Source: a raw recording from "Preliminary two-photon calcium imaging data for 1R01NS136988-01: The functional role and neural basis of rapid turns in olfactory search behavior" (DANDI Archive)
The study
In the fly's central complex, GLNO neurons relay self-motion information through the paired noduli to the compass (EPG) neurons, which track heading. The authors image left and right GLNO neurons in tethered flying Drosophila during mechanical or visual stimulation simulating rotation at different speeds, to ask how mechanosensation contributes to estimating self-rotation during rapid flight turns (saccades).

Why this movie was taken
It is one of many recordings in the collection, from a visual yaw motion session in a 3-day-old female (sub-18; UAS-GCaMP7f;UAS-tdTomato x R76E11-Gal4). The two noduli lie one above the other; which is the fly's left is not stated. Left panel: GCaMP7f, brighter with calcium. Right panel: tdTomato, an activity-independent reference, same field; changes shared by both panels may be movement or focus. The file's channel labels appear swapped, so channels were assigned from their dynamics. The excerpt (raw frames 1002-1787 of 2593) lasts 59.62 s in 131 frames, about 0.46 s apart, each averaging 6 raw frames; background subtracted, smoothed, fixed contrast per panel, no motion or bleaching correction. Stimulus times, wing movements and scale are not given. The excerpt was not chosen for its content and may be uneventful.

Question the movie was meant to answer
Does GLNO calcium signal in each nodulus change during a flight session with visual yaw motion, and how do the two sides compare over time?

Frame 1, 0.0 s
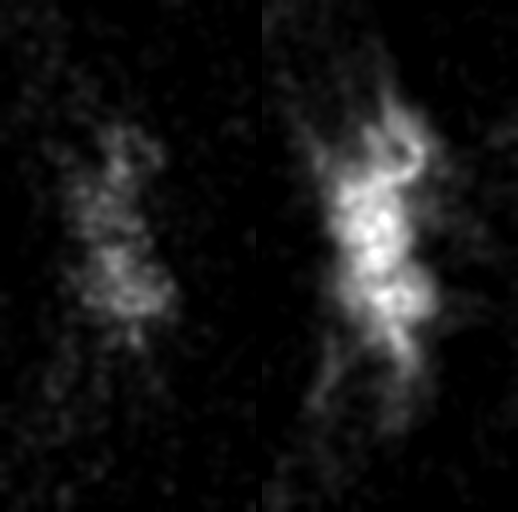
GLNO neurons carry self-motion signals from the lateral accessory lobe and gall into the paired noduli. There, as known from other work, their axon terminals contact PEN neurons, which help shift the EPG heading bump around the compass when the fly turns. Stimulating GLNO neurons inhibits PEN neurons (PMC6150698), so an active nodulus probably holds back the PEN neurons that end there. The turning signal is thought to lie largely in the difference between left and right GLNO activity, so the two noduli need to be read together. Depolarized terminals admit calcium through voltage-gated channels, which GCaMP7f reports over a few hundred milliseconds. The session asks whether visual yaw motion changes that calcium, and whether the sides move oppositely or together.

tdTomato shows the densely packed GLNO arbors of the two adjoining noduli, with thin processes, probably GLNO neurites, running off above and below. At this moment calcium is low in both: GCaMP7f is dim and patchy but still outlines the arbors, consistent with resting or weak tonic activity. The lower nodulus is somewhat brighter, although tdTomato is at least as strong in the upper one, so the difference is probably not just more labelled membrane. It may be a mild imbalance in drive or noise in a single dim frame. Without stimulus times, neither can be tied to a turn.

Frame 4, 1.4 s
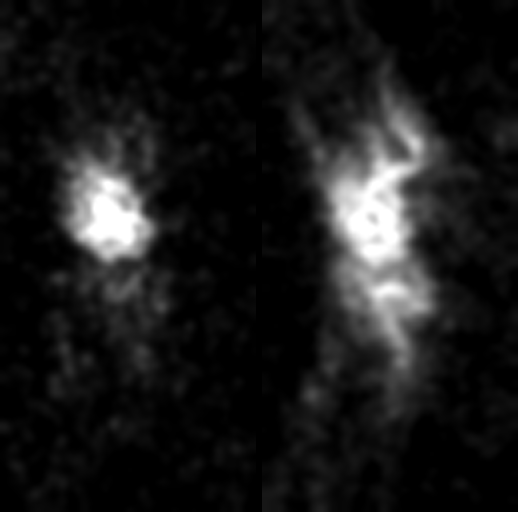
The GLNO terminals in the upper nodulus have just taken in a large amount of calcium while those in the lower one have lost theirs, so the pair has gone from near-balance to strongly one-sided. The lower side first strengthened its lead at 0.5 s, and GCaMP7f then matched in the two noduli at 0.9 s. By 1.4 s the upper arbor has more than doubled, bright enough in its core to reach the top of the display range. The labelled arbor in each nodulus probably comes from only two GLNO cells, the number this driver labels per hemisphere (PMC6150698). A rise across it within one averaged frame therefore suggests that one or both cells were strongly depolarized, opening calcium channels throughout their terminals.

tdTomato also brightens by about a tenth in the upper nodulus, suggesting some movement, focus change or GCaMP7f bleed-through, but far too little to explain the surge. The lower calcium falls by nearly half between 0.9 and 1.4 s while its tdTomato hardly changes. The lower side therefore really dropped below its earlier level, through inhibition or loss of its own drive.

An imbalance like this is what a yaw signal to PEN neurons could look like, but visual motion, a flight turn and spontaneous drive all remain possible.

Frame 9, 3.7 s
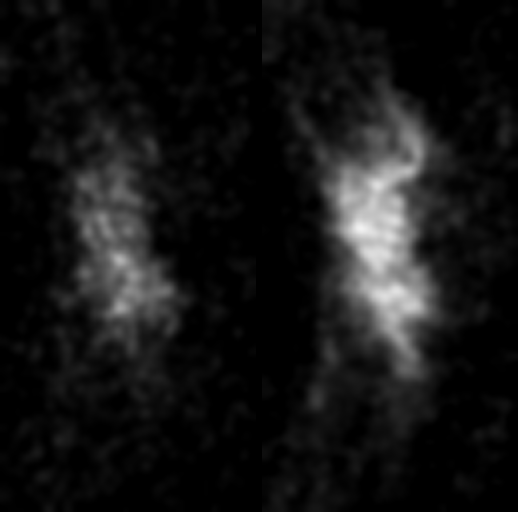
The one-sided drive to the GLNO neurons has ended, and the noduli are back near balance. Calcium in the upper terminals peaked at 1.4 s, sagged but stayed clearly dominant through 3.2 s, then fell steeply by 3.7 s. GCaMP7f would normally fade substantially within a second of a brief burst, so the slow phase suggests continued, weakening input, perhaps adapting, and the late drop suggests that this input stopped.

The lower terminals stayed dim throughout the surge and brightened as the upper ones fell, becoming slightly brighter than them. This resembles the opening balance more than a mirror-image surge. The opposing change strengthens the case that the lower side was suppressed during the event, through either crossed inhibition or loss of its own excitation.

tdTomato also weakens above and strengthens slightly below at 3.7 s, so movement or bleed-through may contribute, but the upper GCaMP7f loss is far larger. An imbalance lasting about two seconds seems longer than a single rapid saccade and would fit sustained yaw motion, though without stimulus times this is a guess.

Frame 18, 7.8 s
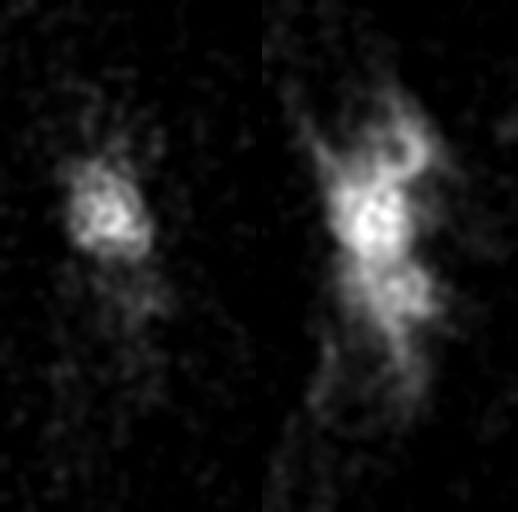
The GLNO pair has now swung both ways, as expected if each side is driven by opposite directions of yaw. Calcium in the lower terminals kept rising after 3.7 s and held a plateau from 4.1 to 5.0 s, about two-thirds as bright as the first upper peak, while the upper ones dimmed. So the lower rise I likened to a return to the opening balance was the start of an opposite surge. It was fading by 5.5 s and both sides were low at 6.0 s. The lead then flickered, upper at 6.4 s and lower at 6.9 s, each for about one averaged frame.

By 7.3 s both noduli are dim again, then the upper terminals refill by 7.8 s. These shared lulls suggest the sides are not a strict seesaw: each probably needs its own excitation, perhaps with crossed inhibition when the other is active. tdTomato brightens above by about a tenth at both 6.4 and 7.8 s, so movement or bleed-through may inflate these rises, but upper GCaMP7f doubles each time.

Such alternation could push the heading bump one way and then back through PEN neurons. Reversing visual motion or the fly's own steering could produce it.

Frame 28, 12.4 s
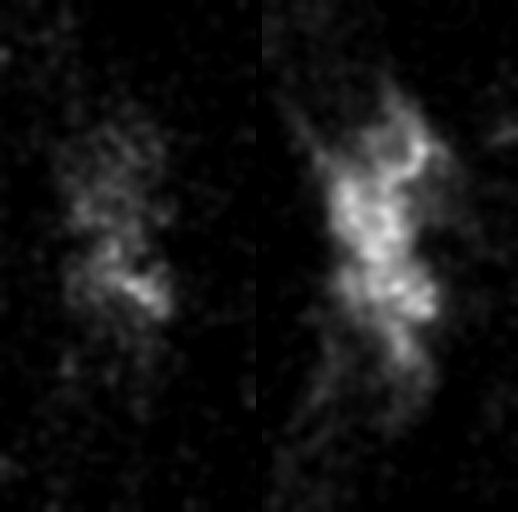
The GLNO neurons feeding the upper nodulus held a sustained but uneven drive for roughly four seconds, then lost it as the balance tipped back to the lower side. GCaMP7f peaks across the upper arbor at 8.3 s, sinks to little more than half by 9.6 s, recovers by 10.1 s and stays high through 11.5 s. Calcium held that long needs continued or repeated entry, probably from ongoing firing, and would fit prolonged yaw motion better than a single saccade. A fall followed by recovery, with no lower surge between, suggests input that varied in strength more than steady adaptation. The upper tdTomato also dims by about a tenth at 9.6 s, so part of that dip may be movement, focus or bleed-through.

The lower terminals stay dim throughout, then brighten by 12.4 s as the upper ones collapse in under a second. This begins like the 3.7 s handover and fits opponent control, through released crossed inhibition or fresh drive from the opposite direction. The lower response is still modest and uneven.

tdTomato again falls above and rises slightly below, but its neurites persist, making GCaMP7f bleed-through likelier than a large focus change.

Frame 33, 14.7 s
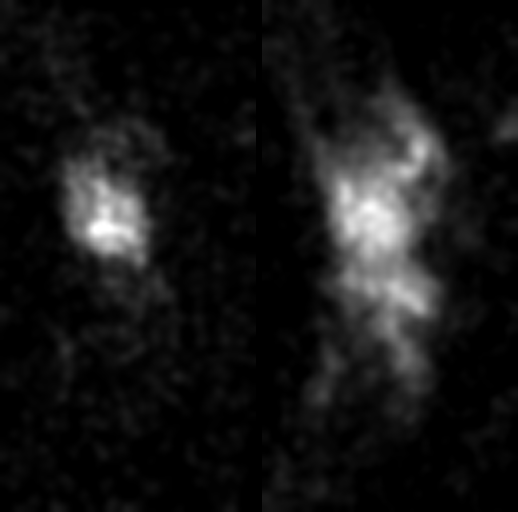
The GLNO neurons passed through a quiet state with a slight lower lead before drive returned to the upper nodulus. The lower terminals' brightening at 12.4 s did not grow into an opposite surge: it stayed at the same modest level through 13.3 s, a little above the upper side, and faded by 13.8 s. Losing drive on one side evidently need not strongly excite the other, which favors separate excitation of each side over simple rebound.

The upper terminals then refilled in two steps, modestly at 14.2 s and strongly by 14.7 s, a more gradual onset than the first surge, perhaps reflecting ramping input. As they filled, the lower terminals faded below their quiet-period level while their tdTomato remained clear, consistent with crossed inhibition or withdrawn tonic drive. tdTomato brightens modestly above, so bleed-through or movement may contribute.

The curved process above the upper arbor stays bright in tdTomato but dim in GCaMP7f, suggesting that calcium entry is concentrated in the terminals, unless that process belongs to another labelled cell.

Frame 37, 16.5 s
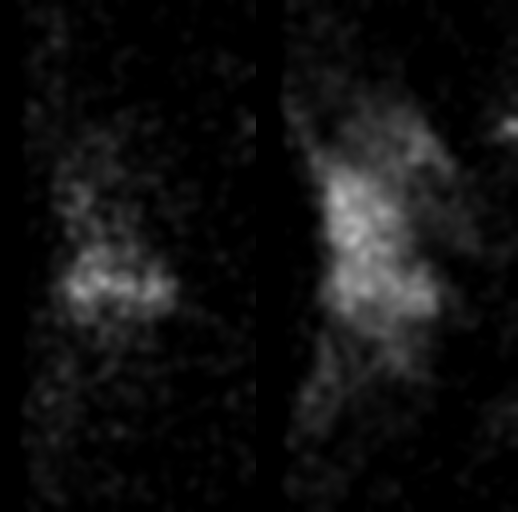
The GLNO pair has handed its drive over again, with the lower side now clearly ahead. Calcium in the upper terminals drained steadily from 14.7 to 16.1 s, which would fit a weakening input or GCaMP7f fading after a short burst. The lower terminals stayed dim until 15.6 s, emerged faintly at 16.1 s while the upper arbor was still lit, and clearly dominated by 16.5 s as the upper GCaMP7f nearly vanished.

The lower level is only slightly above that at 12.4 s, when no surge followed, but the upper side has fallen further, so the imbalance is larger. One frame cannot separate fresh lower excitation, perhaps from yaw reversing direction, from release of crossed inhibition or returning tonic drive.

At 16.5 s tdTomato shows a changed arbor outline, a fainter curved process and new fine processes below, so the tissue moved or shifted focus. That may exaggerate the upper loss in the last step, but the handover had begun by 16.1 s, and the lower tdTomato fell slightly as lower calcium rose. Whether the movement accompanied a flight maneuver is unknown.

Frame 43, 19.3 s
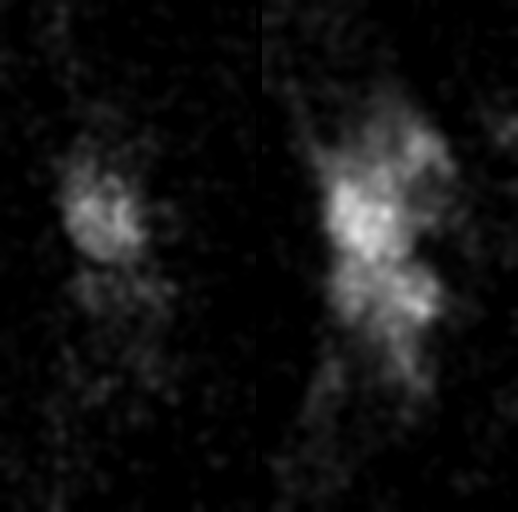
The GLNO neurons feeding the lower nodulus held their drive for about 1.4 s, lost it, and only then did the upper side take over. GCaMP7f stays high in the lower terminals from 16.5 to 17.9 s, which probably required continued firing, then drops at 18.3 s and leaves both noduli dim and nearly matched at 18.8 s. The upper terminals refill across their arbor by 19.3 s, while the lower ones stay faint.

Because the lower calcium fell before the upper visibly rose, the lower input probably ended on its own, rather than being shut off by the upper side's activation. A yaw signal slowing through zero and reversing would fit, but remains a guess.

The curved process in tdTomato regains clarity by 17.4 to 17.9 s while lower dominance persists, so the displacement at 16.5 s did not create that imbalance. The modest upper tdTomato gain at 19.3 s may again include bleed-through.

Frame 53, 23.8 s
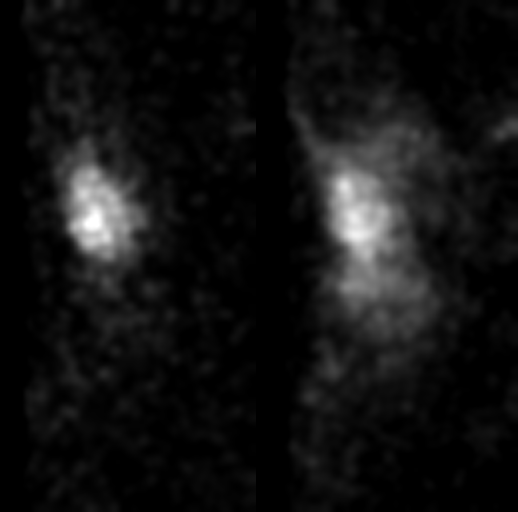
The GLNO neurons feeding the upper nodulus have entered another sustained drive, after a false start. I called 19.3 s a takeover, but it was brief: by 20.2 s the upper terminals had lost most of their calcium and the pair was dim and nearly balanced. At 20.6 s both arbors held modest calcium, so weak activity on the two sides can coexist.

By 21.1 s, one averaged frame later, GCaMP7f had doubled to a bright level across the upper arbor, and it is still high at 23.8 s with little sag, which probably requires continued firing, perhaps from prolonged yaw motion in one direction. The lower terminals fell below their balanced level as the upper ones surged, while their tdTomato stayed clear through 22.9 s. This repeats the 14.7 s pattern and fits crossed inhibition, or withdrawn tonic drive, that appears only when the opposite side is strongly active.

At 23.8 s tdTomato blurs the curved process and dims the lower arbor, suggesting movement or a focus shift, so the latest lower-side dimness is less reliable, but the imbalance was already established.

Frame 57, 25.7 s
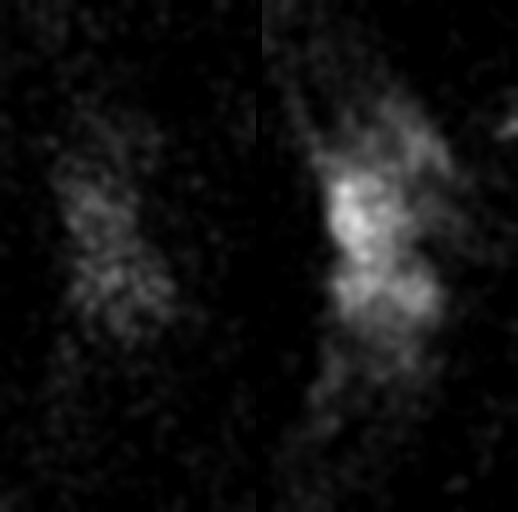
The GLNO neurons feeding the upper nodulus have lost their sustained drive, and the pair has returned to weak, nearly balanced activity. Calcium in the upper terminals held through 24.3 s, fell sharply by 24.8 s, then declined more slowly to a dim level by 25.7 s. A plateau, a steep drop and a tail fit input that stopped fairly abruptly, followed by calcium clearance and GCaMP7f unbinding, rather than gradual adaptation.

The lower terminals stayed nearly dark until 25.2 s, although their tdTomato was already clear by 24.8 s. Their silence was therefore real, easing my doubt at 23.8 s about focus. By 25.7 s they hold modest calcium, about equal to or slightly above the upper side, with little matching tdTomato change.

This resembles the opening balance: the lower side probably regained tonic activity as crossed inhibition or withdrawal of its drive ended. Whether it is instead the start of an opposite surge cannot yet be told.

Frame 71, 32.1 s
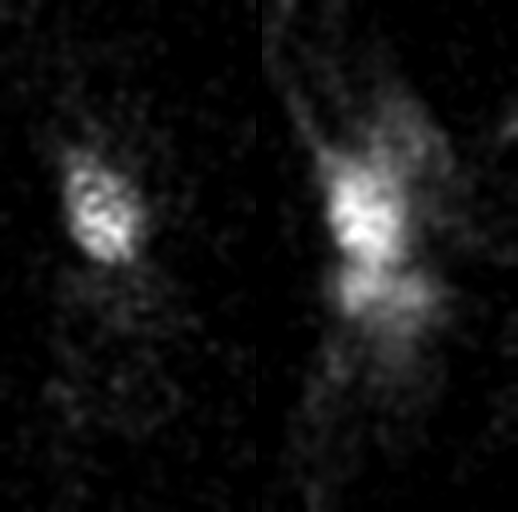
The GLNO pair has gone through a full alternation, upper to lower and back to upper, settling the question left at 25.7 s: that balance was a pause before the upper side resumed, not the start of a lower surge. Calcium fills the upper terminals by 26.6 s, has faded by 28.0 s, and gives way to a lower plateau that holds for about two seconds, from 28.9 to 30.7 s, and so probably needs continued firing. Both sides are weak at 31.2 s, with the lower still ahead, before the upper arbor refills strongly by 32.1 s and the lower dims.

At 28.0 and 28.4 s the lower terminals are almost dark beside only modest and then weak upper calcium, though their tdTomato is clear. Suppression is therefore not limited to strong opposite activity, as I proposed at 23.8 s; it probably follows the direction of input.

The lower plateau is only slightly dimmer than the upper burst before it, and the lower arbor is also fainter in tdTomato, so the two drives may have been similar in strength. tdTomato brightens above at 32.1 s, probably partly bleed-through, but is fairly steady across the lower-dominant phase.

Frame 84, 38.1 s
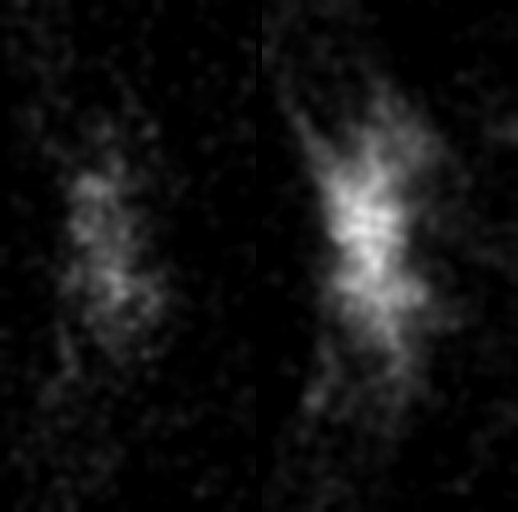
The GLNO neurons feeding the upper nodulus fired two separate bursts, with no lower surge between them, before the pair returned to weak balanced activity. Calcium in the upper terminals is high at 33.0 s, declines to a dim level by 34.4 to 34.9 s, is high again at 36.2 s and has fallen by nearly half at 37.1 s. Input from one side can therefore pause and resume without reversing, perhaps as yaw in one direction slows and speeds up, or as two turns the same way.

The lower terminals stay faint throughout, even at the 34.9 s trough, and are still nearly dark at 37.1 s beside moderate upper calcium. They recover by 37.6 s, as the upper side drops to the same level, and the two stay matched at 38.1 s. Recovery to balance and no further argues against a strong automatic rebound, and fits delayed release from inhibition or returning tonic drive.

tdTomato stays strong above at 34.9 s, so that trough is a real loss of calcium. At 38.1 s the tdTomato outline changes, so a small tissue shift makes the exact balance uncertain.

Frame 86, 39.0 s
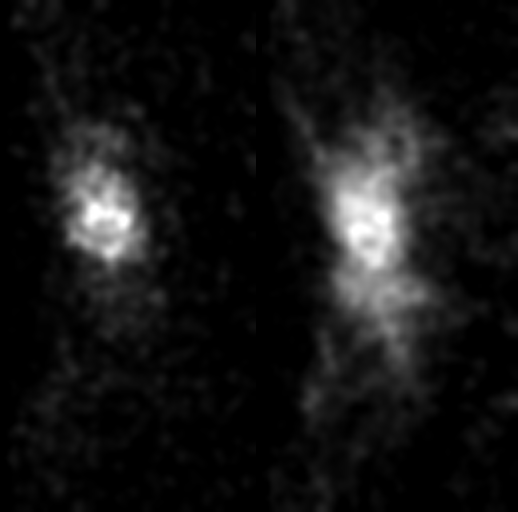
The GLNO neurons feeding the upper nodulus have fired again, so the balance at 38.1 s was only a brief pause. Calcium fills the upper terminals within one averaged frame, by 38.5 s, and is slightly higher at 39.0 s, most likely from a shared, abrupt input. This is the third upper activation since 33.0 s without a lower surge between them, which suggests repeated or fluctuating drive in one direction rather than alternating yaw.

The lower terminals lose their modest calcium in the same step, while their tdTomato remains clear. Their loss is therefore probably real, and its timing fits crossed inhibition or withdrawn tonic drive arriving together with the upper side's excitation; half-second averages cannot show which came first.

Calcium is strongest in the core of the upper arbor, nearest the lower nodulus. tdTomato shows a similar bright core and small gap there, so denser terminals or bleed-through may explain this pattern better than a local calcium hotspot.

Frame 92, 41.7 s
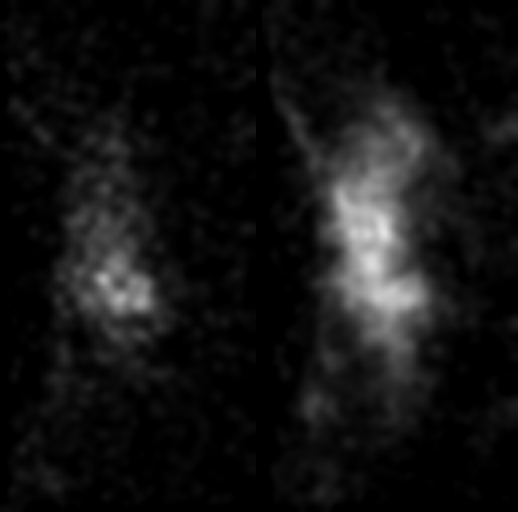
The GLNO neurons feeding the upper nodulus kept up their drive for about two seconds, then lost it, and the balance has tipped to the lower side. Calcium in the upper terminals stays high from 38.5 to 40.4 s, loses a third by 40.8 s and half by 41.3 s, and is dim by 41.7 s. That steady fall is about as fast as the one after 24.3 s, so it fits input that stopped, followed by calcium clearance and GCaMP7f unbinding, although a quick taper would look alike.

The lower terminals stay nearly dark through 40.8 s, emerge faintly at 41.3 s and clearly lead by 41.7 s. Their rise begins only once the upper calcium has halved, so delayed release from inhibition, returning tonic drive or fresh excitation from reversed yaw could all explain it. The lead is larger than at any point since the upper side resumed at 32.1 s, but one frame cannot show whether a lower surge will follow.

tdTomato also weakens above and strengthens in part of the lower arbor at 41.7 s, so movement or bleed-through may exaggerate the final tilt. The upper loss was already clear while its tdTomato remained strong.

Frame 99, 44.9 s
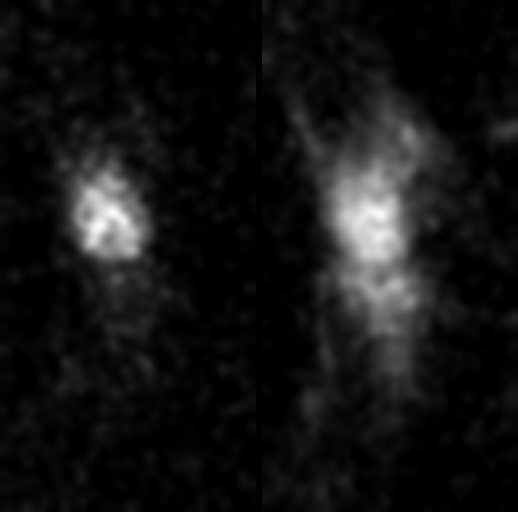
The GLNO pair has completed another exchange, with the lower tilt at 41.7 s becoming a moderate, sustained phase before drive returned to the upper side. Calcium in the lower terminals stays raised through 43.1 s and spreads across more of the arbor. That is higher and longer-lasting than the balanced level at 38.1 s, so it probably reflects fresh excitation, such as reversed yaw, more than returning tonic drive alone.

The lower calcium has fallen by 44.0 s, while the upper arbor is still dim. As at 18.3 s, the lower input therefore probably weakened before strong upper activation could shut it off. The upper terminals then refill in two steps, modestly at 44.5 s and strongly at 44.9 s, which would fit a signal passing through zero and ramping the other way.

The lower terminals are nearly dark by 44.9 s, consistent with crossed inhibition or lost tonic drive. Their tdTomato also weakens in that step, so movement may exaggerate the final drop, but the earlier decline came with steady tdTomato.

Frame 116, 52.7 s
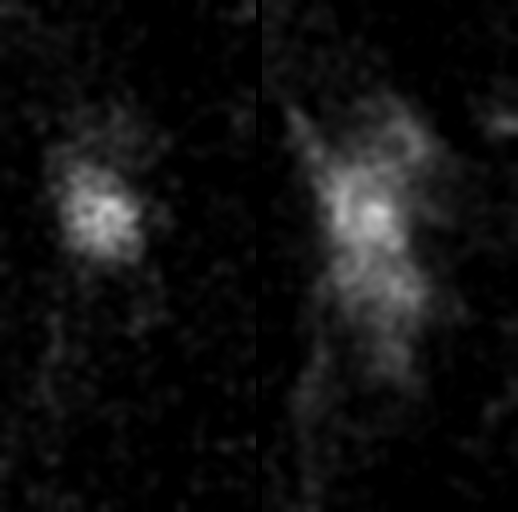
The GLNO neurons feeding the upper nodulus have stayed the more active side for nearly eight seconds, the longest one-sided phase so far. Upper calcium falls by about two-fifths by 46.3 s, recovers to a second peak at 48.2 s, dips again briefly at 50.4 s and is otherwise moderate through 52.7 s. The upper side leads the lower by at least threefold at every moment, so this is one phase of varying strength, without a full pause. It needs repeated or continued calcium entry and would fit prolonged yaw drive in one direction that changes in speed.

The lower terminals remain nearly dark, even at both dips, while their tdTomato stays visible. Partial loss of upper drive therefore did not release them, as at 37.1 s, which fits inhibition or withdrawn tonic drive that outlasts a brief weakening.

The lower level after 48.2 s could be slow adaptation or weaker input, but tdTomato also fades in both arbors by 52.7 s, and above at 46.3 s, so movement, focus or bleaching may exaggerate these declines.

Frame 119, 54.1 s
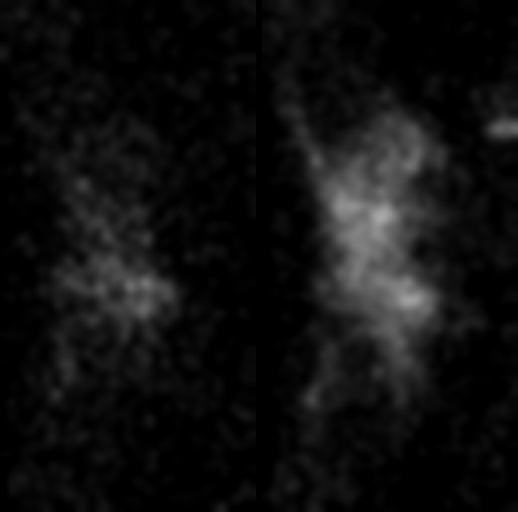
The GLNO neurons feeding the upper nodulus have lost their long drive, and the balance has tipped to the lower side. Calcium in the upper terminals falls step by step, from moderate at 53.2 s to dim at 53.7 s and faint by 54.1 s. The upper tdTomato is nearly steady from 52.7 to 53.7 s, so this is a real loss of calcium. A fall spread over more than a second would fit input that tapered off, or one that stopped and left GCaMP7f to decay.

The lower terminals are still barely visible at 53.7 s, then fill modestly across their arbor by 54.1 s. As at 41.7 s, they rise only once the upper calcium is mostly gone, so released inhibition, returning tonic drive or reversed yaw all remain possible. The lower tdTomato had already recovered by 53.7 s, while lower calcium was still near its floor, and it changes little at 54.1 s. The rise is therefore probably real calcium, although one frame cannot show whether it will be sustained.

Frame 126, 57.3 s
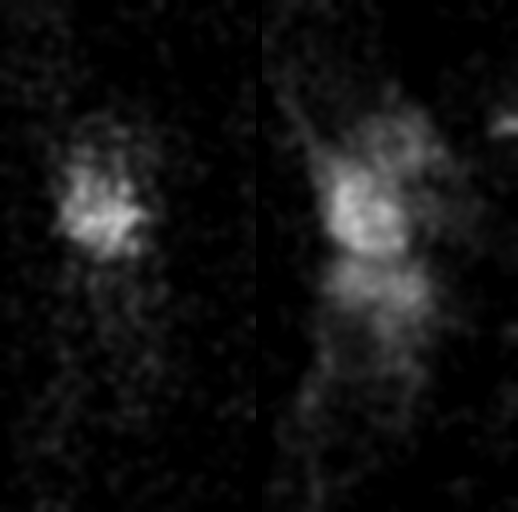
The GLNO pair has completed another lower-to-upper exchange, so the lower tilt at 54.1 s was sustained. Calcium in the lower terminals stays modestly raised for over two seconds, highest at about 55.5 s, while upper calcium is at its lowest of the recording. This long plateau needs continued entry. It is dimmer than earlier lower phases, but tdTomato in the lower arbor has faded too, so restored tonic drive and a lower drive of ordinary strength, as from opposite yaw, both remain possible.

By 56.9 s the lower terminals have faded and the upper ones have risen slightly, leaving both dim and nearly matched. The upper arbor then fills strongly within one averaged frame, by 57.3 s, as the lower one goes nearly dark. As at 44.9 s, the exchange passes through balance, consistent with a yaw signal crossing zero, with crossed inhibition or lost tonic drive completing the lower silence.

At 57.3 s tdTomato also brightens above and weakens below, so movement or bleed-through may exaggerate the contrast, but the GCaMP7f change is much larger.

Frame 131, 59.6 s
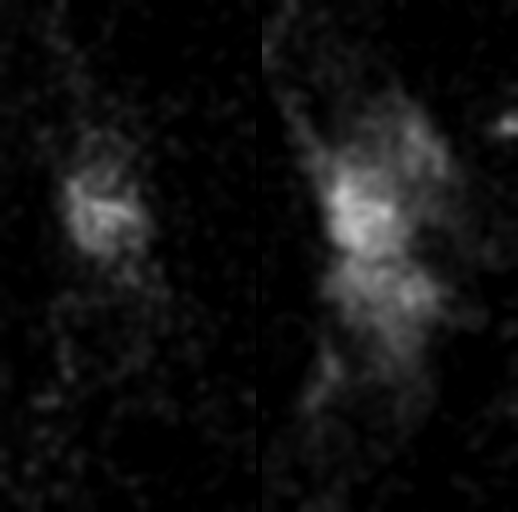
The GLNO neurons feeding the upper nodulus are still the active side, but their drive is weakening unevenly. Calcium in the upper terminals peaks around 57.8 s, is lower by 58.7 s, partly recovers at 59.2 s and is moderate at 59.6 s, while upper tdTomato stays steady, so most of this loss is real. Such a sag probably reflects continued but fluctuating or declining input, since GCaMP7f alone would fade faster after a brief burst.

The lower terminals stay nearly dark despite clear tdTomato, with only faint patches by 59.6 s. As at 46.3 s, partial loss of upper drive does not release them, consistent with inhibition or withdrawn tonic drive that persists while the input keeps its direction.

Over the minute, strong activity alternated between the noduli, with the upper side leading about three times as long as the lower. Upper surges also looked brighter, but the upper arbor is brighter in tdTomato, and tdTomato lost over a quarter of its signal on both sides during the minute, so comparing strengths between sides or between early and late surges is unsafe. The alternation fits an opponent yaw signal to PEN neurons, but without stimulus times visual motion cannot be shown to cause it.

